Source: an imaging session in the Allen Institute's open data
# What a dendrite in visual cortex hears, synapse by synapse

On one thin dendrite, 85 µm below the surface of a mouse's visual cortex, two inputs sit 2.4 µm apart. One releases glutamate in sharp pulses, one for each passing stripe, and mainly when the stripes move in one direction. The other prefers a quite different orientation, accepts motion either way and barely pulses. The same 36 µm of dendrite also carries two inputs that announce any new grating with a burst.

This session catches such signals as they arrive, before the receiving neuron has added them up. The inputs disagree about orientation, yet the pulsing ones largely agree about where in the world to look. There were two surprises. Occasional stationary stripes evoked about twice the opening transient of moving ones. And one input followed the mouse's small body movements, most strongly when the screen was blank.

## The system and the experiment

A neuron in the upper layers of visual cortex receives thousands of excitatory synapses, from nearby cortical cells, from the thalamus and from other cortical areas. Each can release glutamate when its axon fires. Here the dendrites carried iGluSnFR4f, a surface protein that brightens on binding glutamate. In other work it rises in under 2 ms and decays in about 26 ms (Aggarwal and colleagues, Nature Methods, 2025). A flickering spot on a dendrite therefore reports the activity of some other neuron, the one that sent the axon.

The animal was a four-month-old male wild-type mouse, head-fixed on a wheel, with no task. A fast two-photon microscope followed two fields at once. The upper field, 85 µm deep and probably in layer 1, held six short stretches of dendrite with 81 release sites. The deeper field, at 131 µm and probably in layer 2/3, held 23 sites on processes near a labelled cell body. The records give neither the cell type nor the exact visual area, and the branches cannot be assigned to one cell.

Sites less than 2 µm apart often seemed to be one synapse seen twice. Keeping only sites at least that far apart leaves 59, which are called inputs below. Response sizes are percentage changes in fluorescence from the level on a grey screen.

For about six minutes the mouse watched full-screen, full-contrast gratings, each shown for two seconds with one second of grey between. The stripes repeated every 25° and drifted at two cycles per second in one of 14 directions, from 0° to 292.5°. Each direction came seven times, mixed with seven identical stationary gratings and seven blanks. The experimenter noted a cataract in the eye opposite the imaged hemisphere, which is the eye that normally supplies most of its input. All the measurements below come from this one mouse.

## 1. Some tuned inputs pulse with the stripes and others hold steady

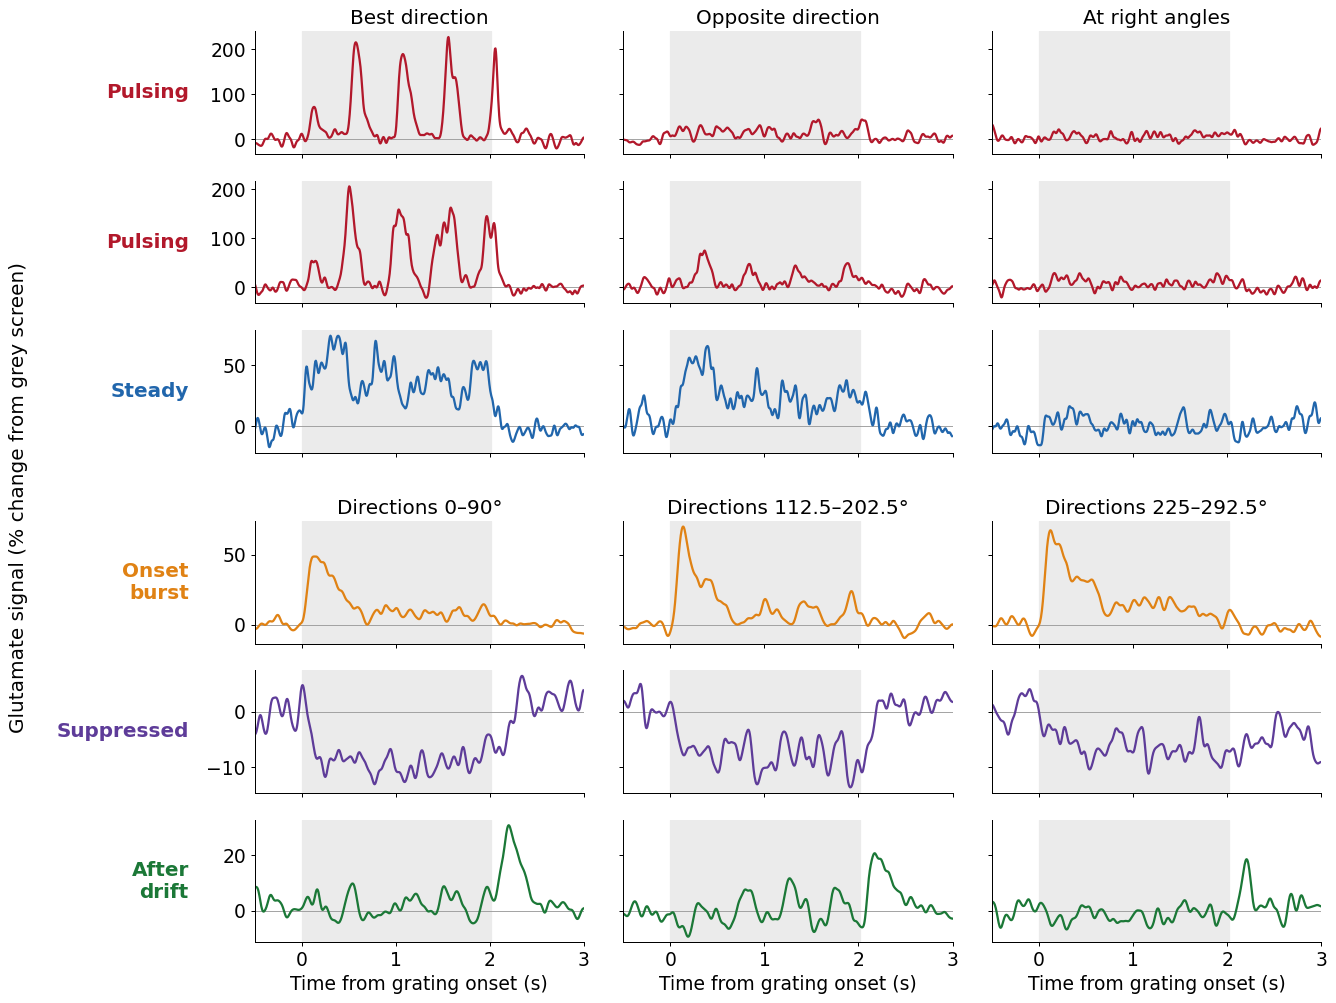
The figure shows the average responses of six chosen sites, with the grating period shaded. Despite the cataract, vision reached most inputs. Of the 59, 41 distinguished between drift directions and 50 carried a rhythm locked to the stripes. On trials not used to choose its best direction, the average tuned input rose 23% for that direction, 15% for directions 22.5° away and 4% at right angles. Together the inputs identified which of the 14 directions was on the screen in 81% of single trials, where guessing gives 7%.

The 31 strongest tuned inputs spanned two styles, with several near the dividing line. Eighteen pulsed. Their 2 Hz oscillation was typically 1.15 times their mean response, so that release fell close to its resting level between stripes, and the best of them tripled in brightness at each pulse. The other 13 were comparatively steady, with a typical ratio of 0.39.

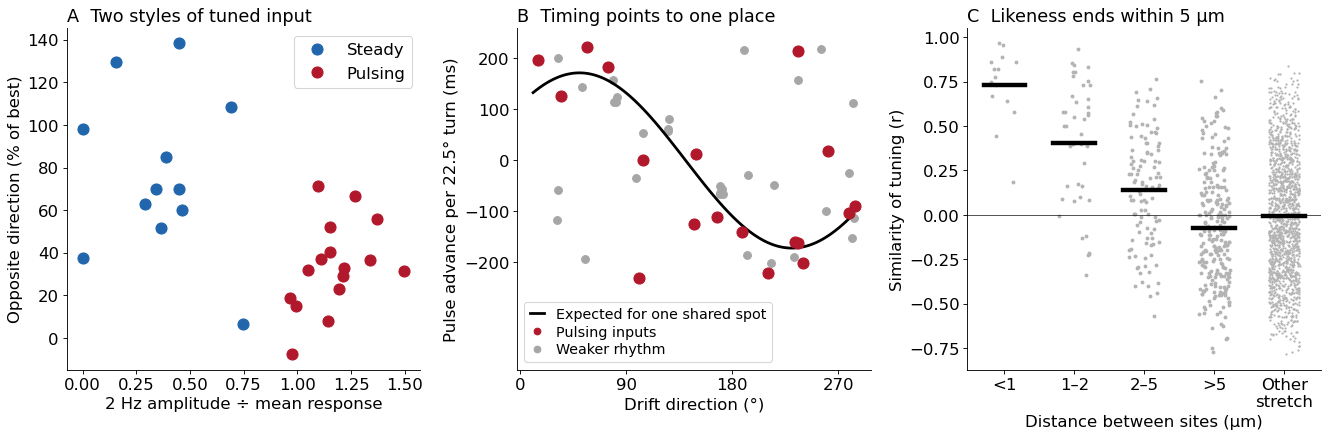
The pulsing inputs cared more about direction (panel A). Reversing the motion left them with 33% of their best response, whereas steady inputs kept 70%. The link between pulsing and direction selectivity was moderate, a correlation of 0.46, and remained after allowing for brightness, response size and field. Both kinds lost most of their response when the grating turned through a right angle, with no reliable difference between them.

These styles resemble the classical simple and complex cells of visual cortex. A simple cell has separate zones for light and dark, and fires when the stripes line up with them. A complex cell pools over stripe positions and fires throughout. The likeliest reading is that both kinds of cell send axons to these dendrites, sometimes to neighbouring spots. Thalamic cells also pulse with stripes, however, and could supply some of the pulsing inputs.

A duller explanation may account for some steady inputs. Several unresolved synapses, pulsing at different moments, would also look steady. The evidence for simple-like inputs is therefore firmer than the evidence for complex-like ones.

## 2. The rhythmic inputs look at nearly the same place

The timing of a pulse depends on where the sending cell looks, its receptive field. Rotating a grating about its centre shifts the stripes little near the centre and much more far from it. The change in pulse time from one direction to the next thus gives away the position of the receptive field.

Those changes, up to about 200 ms per step, followed a common curve across inputs (panel B). They pointed to one spot about 22° from the centre of the pattern. Agreement with that spot was 0.44 on a scale where 1 is perfect, and 500 shuffles never exceeded 0.21. The two imaging fields, taken separately, gave spots 3° apart. The pulsing inputs lay a median of about 5° from the spot defined by the other inputs, measured along the one axis their timing reveals. Unrelated timing would give 16°. A few lay much farther out, up to 22° away.

The probable cause is the cortical map of visual space: nearby cells view nearby places, and these axons probably come from nearby or from the matching part of the thalamus. Published spine recordings in mice show a much wider scatter, about 26° in standard deviation (Iacaruso and colleagues, 2017, as summarised by Kirchner and Gjorgjieva, Nature Communications, 2021). The two figures are not directly comparable, because timing locates only rhythmic inputs and can mistake a very distant receptive field for a close one. My guess is that the pulsing inputs are the local core of a more scattered population.

Looking at one place brought the inputs only partly into step. Their average carried a 2 Hz ripple of 2.0%, against about 5% had all pulses coincided and 1.3% for random timing. A cell that simply added such a mixture would lose more than half the rhythm. Complex cells are classically built by a similar cancellation, though from inputs that share an orientation, which these did not.

## 3. Sharing a branch does not mean sharing a preference

Tuned sites in the upper field resembled each other only at very short range (panel C). Their tuning curves correlated at 0.73 when under 1 µm apart, as well as a site correlated with itself on other trials. The value fell to 0.40 at 1–2 µm and 0.14 at 2–5 µm. Beyond 5 µm it was −0.07, no higher than between separate stretches of dendrite (−0.01).

Most of the short-range likeness probably comes from light or glutamate spreading out of a single synapse. The small excess at 2–5 µm exceeded shuffles and could be true clustering, but spread cannot be excluded there either. The absence of branch-wide order fits earlier work, in which synapses cluster by orientation in ferrets but not in mice (summarised by Kirchner and Gjorgjieva, 2021).

Pooled over its six stretches, the upper field received much the same average for every direction, between 4.5% and 7.5%. Single stretches were less even, and four of the six had a reliable preference. One, with nine inputs, received 17% for its best direction and 3% for its worst. None was more lopsided than a random draw of preferences would make it, so a few strong synapses can bias a branch without any sorting.

The 16 inputs of the deeper field were similarly lopsided, at 17% and 5%. Their preferences agreed somewhat more than chance, but not once the strongest input was set aside, and the experimenter doubted this field's quality. They give no firm sign that dendrites near a cell body choose their inputs more narrowly.

## 4. Selectivity arrives at once, and an unselective surge then fades

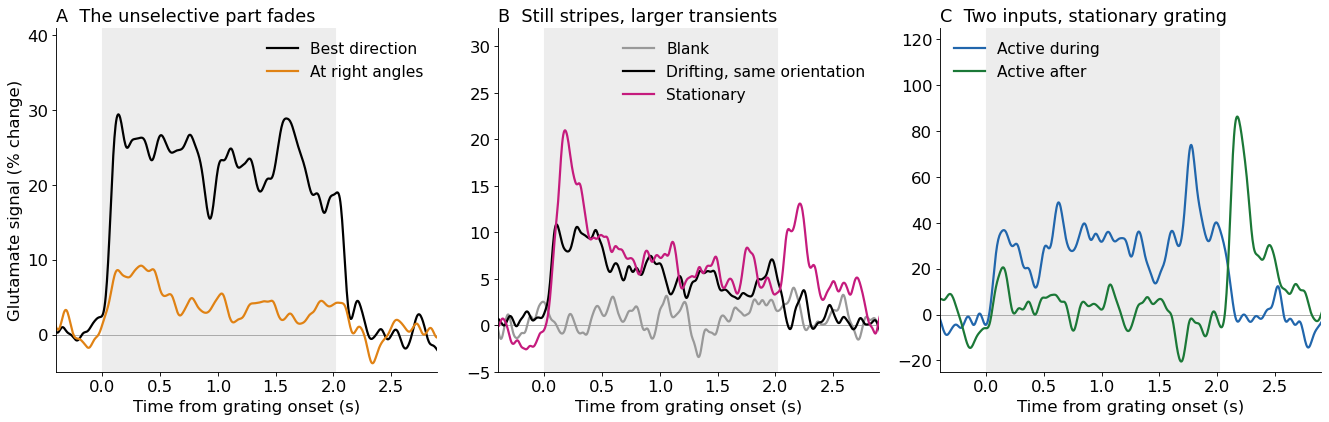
Glutamate in the upper field reached half its peak 70 ms after a grating appeared. Pulsing and steady inputs arrived at about the same time, 70 and 65 ms, although a delay of one synapse between them would be too short to detect. The deeper field may have led, at 50 ms, but its estimate was loose (35–75 ms).

The earliest release was already selective. The pattern across all sites between 75 and 125 ms identified the direction on 59% of trials, against 44% for a typical later window of the same length. Once the grating had gone, this fell to 10%, close to guessing.

The average upper-field signal peaked at 11% and sank to 4% in the second half of the stimulus. What faded was mainly the unselective part (panel A). Between the first and last half-second, the response of tuned inputs to gratings at right angles fell from 7.7% to 3.0%. The extra response to the best direction held, at 18% and then 19%.

The glow of all the imaged tissue in the upper field fell almost identically, from 6.9% to 3.5%. The unselective part at tuned sites could therefore be largely stray signal from surrounding synapses, and its fading need not mean that individual axons sharpen their tuning.

Two inputs did carry a strong surge of their own. They rose by 49% and 38% in the first 300 ms, against 9% for the median site, and fell back to 9% in the last second. Both answered all 14 directions, and their bursts stood out from the noise on 83% and 90% of single trials.

Synaptic depression alone would be expected to wear down the most active synapses most, yet the selective response held up. More probably, a sudden pattern briefly excites a broadly tuned set of axons, which inhibition and adaptation then quieten while the well-matched ones keep firing.

## 5. Rare stationary stripes give larger transients than moving ones

For the first 120 ms, a stationary grating and a drifting grating of the same orientation evoked similar release in the upper field, 6% and 8% (panel B). Then they parted. Over the next 200 ms the stationary grating evoked 18% and the drifting one 9%. The excess appeared at 63 of the 81 sites, and less clearly in the deeper field. After half a second the two stimuli were again alike.

The difference returned when the stripes vanished. Removing a stationary grating lifted the signal from 6% to 11%, with a rise on six of the seven trials. Removing a drifting grating let it fall to 2%. Some inputs divided the work sharply (panel C). One held at 33% during the stationary grating and dropped to 2% afterwards. Another sat at 1% through most of the grating, then jumped to 54%.

The probable mechanism is that a fixed pattern stays put. Stationary stripes rest on the same light and dark zones long enough for a slow response to build, whereas drifting stripes reverse within 250 ms. When a fixed pattern gives way to grey, each adapted patch of retina signals the opposite contrast, as in an afterimage, and cells that prefer the reversed stripes take their turn. In support, an input's pulse timing under drifting stripes partly predicted whether it favoured the appearance or the removal of stationary ones (correlation 0.38, p = 0.015).

Five of the seven stationary trials happened to fall within 35 seconds, but drifting trials close to them in time gave ordinary responses. The wheel was nearly still at the onset of five of the seven, so startle is unlikely. Surprise is harder to exclude, since stationary gratings were rare and the largest response followed the longest wait. Equally rare blanks, however, evoked nothing reliable (0.8%).

## 6. A few inputs signal that the stripes are absent or have just left

At three places on the dendrites, glutamate fell during drifting gratings, by 4% to 9% and for all 14 directions (first figure, fifth row). The stronger two also differed reliably from blank trials. A fall suggests that these axons release continuously on a grey screen and are quietened by pattern.

Cells suppressed by contrast have long been known in the visual system, at roughly 1–5% of neurons, and in mouse cortex many are inhibitory VIP cells (Millman and colleagues, eLife, 2020). The signal here is glutamate, so it indicates an excitatory route for the same message, at two or three of 59 inputs. The axons could come from the thalamus or from cortical cells that gratings inhibit.

Two other sites, on separate stretches, gave no net response during drifting gratings but rose by 15% and 12% after they ended, peaking about 170 ms after the stripes disappeared (first figure, bottom row). Neither rose after a stationary grating (−8% and −2%), the reverse of the population as a whole. A rebound from inhibition driven by motion would explain this, but it is a guess.

## 7. Small movements of the body reach the dendrites

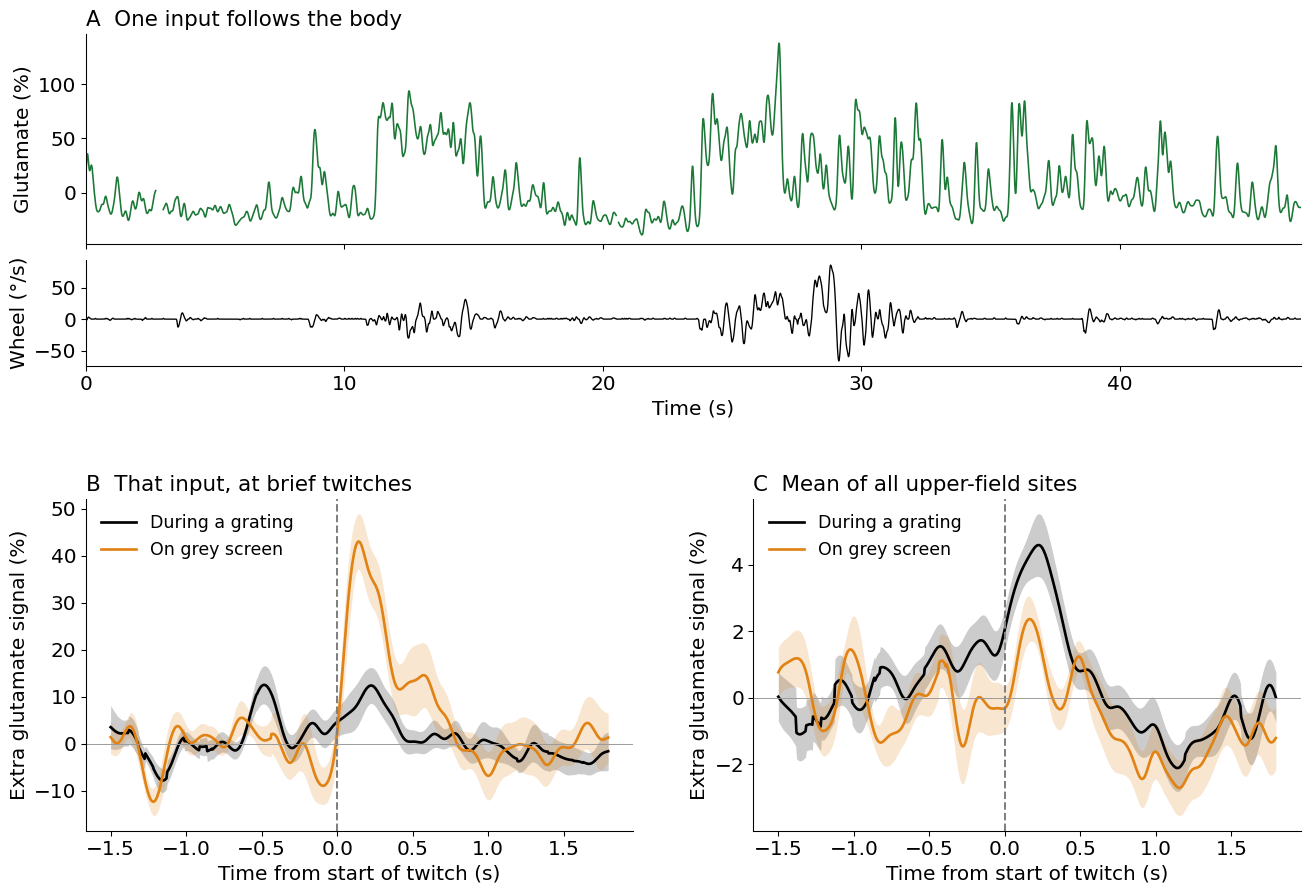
The mouse never ran for any sustained time. It shuffled in eight bouts and made 46 isolated twitches, which typically rocked the wheel by just over one degree. In the 300 ms after a twitch began, upper-field glutamate rose 2.9% above what the stimulus predicted. That is about half the average response to a grating, and a rise followed 39 of the 46 twitches. There was no reliable rise in the preceding half-second, so these inputs gave no clear warning of the act. A dip of 1.6% followed about a second later, which could be neural or could reflect blood vessels absorbing more light.

The widespread signal reached a higher level during gratings than on grey (panel C, where bands show standard errors), but it also started higher. The step at the twitch itself, about 2.6% against 1.7%, did not differ reliably.

One input did depend on the screen. It had almost no average response to gratings, but rose about 30% during the shuffling bouts (panel A). At twitches it reached half its peak within about 100 ms of the wheel moving, and it rose by 34% on grey but only 9% during gratings (panel B).

Movement of the brain is the obvious rival, and allowing for image shifts did remove more than half of this input's signal during the long bouts. But its twitch response on grey survived intact, and twitches of the same size did far less during gratings. Four neighbouring sites within about 2 µm changed by 5% or less in the bouts. The widespread twitch response also largely survived the allowance (2.6%).

Two routes could contribute. Head-fixed mice can move their eyes together with attempted head movements (Zahler and colleagues, eLife, 2021), and an eye movement would jerk the scene across the retina. The single input that responds best on a featureless screen more likely carries a non-visual signal. The pulvinar nucleus of the thalamus is known to send such a signal to visual cortex around eye movements (Miura and Scanziani, Nature, 2022). Without eye or pupil measurements, neither route can be confirmed or separated from brief arousal.

## What remains unknown

Neither movement nor slow drift explains the visual tuning. Tuning curves agreed between still trials and trials with movement (median correlation 0.64) about as well as between early and late repeats (0.67), and the average response did not run down.

The sites were found because they were active, so the fractions describe detectable synapses, and quiet ones are missing. The cataract may have altered latencies, the balance between the eyes and the preference for slow stimuli. Above all, the receiving neurons' answer is unknown. A red voltage sensor was also imaged, but its visual response at these sites was fully explained by green light leaking into the red detector. The session shows that dendrites within a quarter of a millimetre of cortex are offered orientation, stripe position, onsets, endings and body movement. It cannot show which of these the cells pass on.

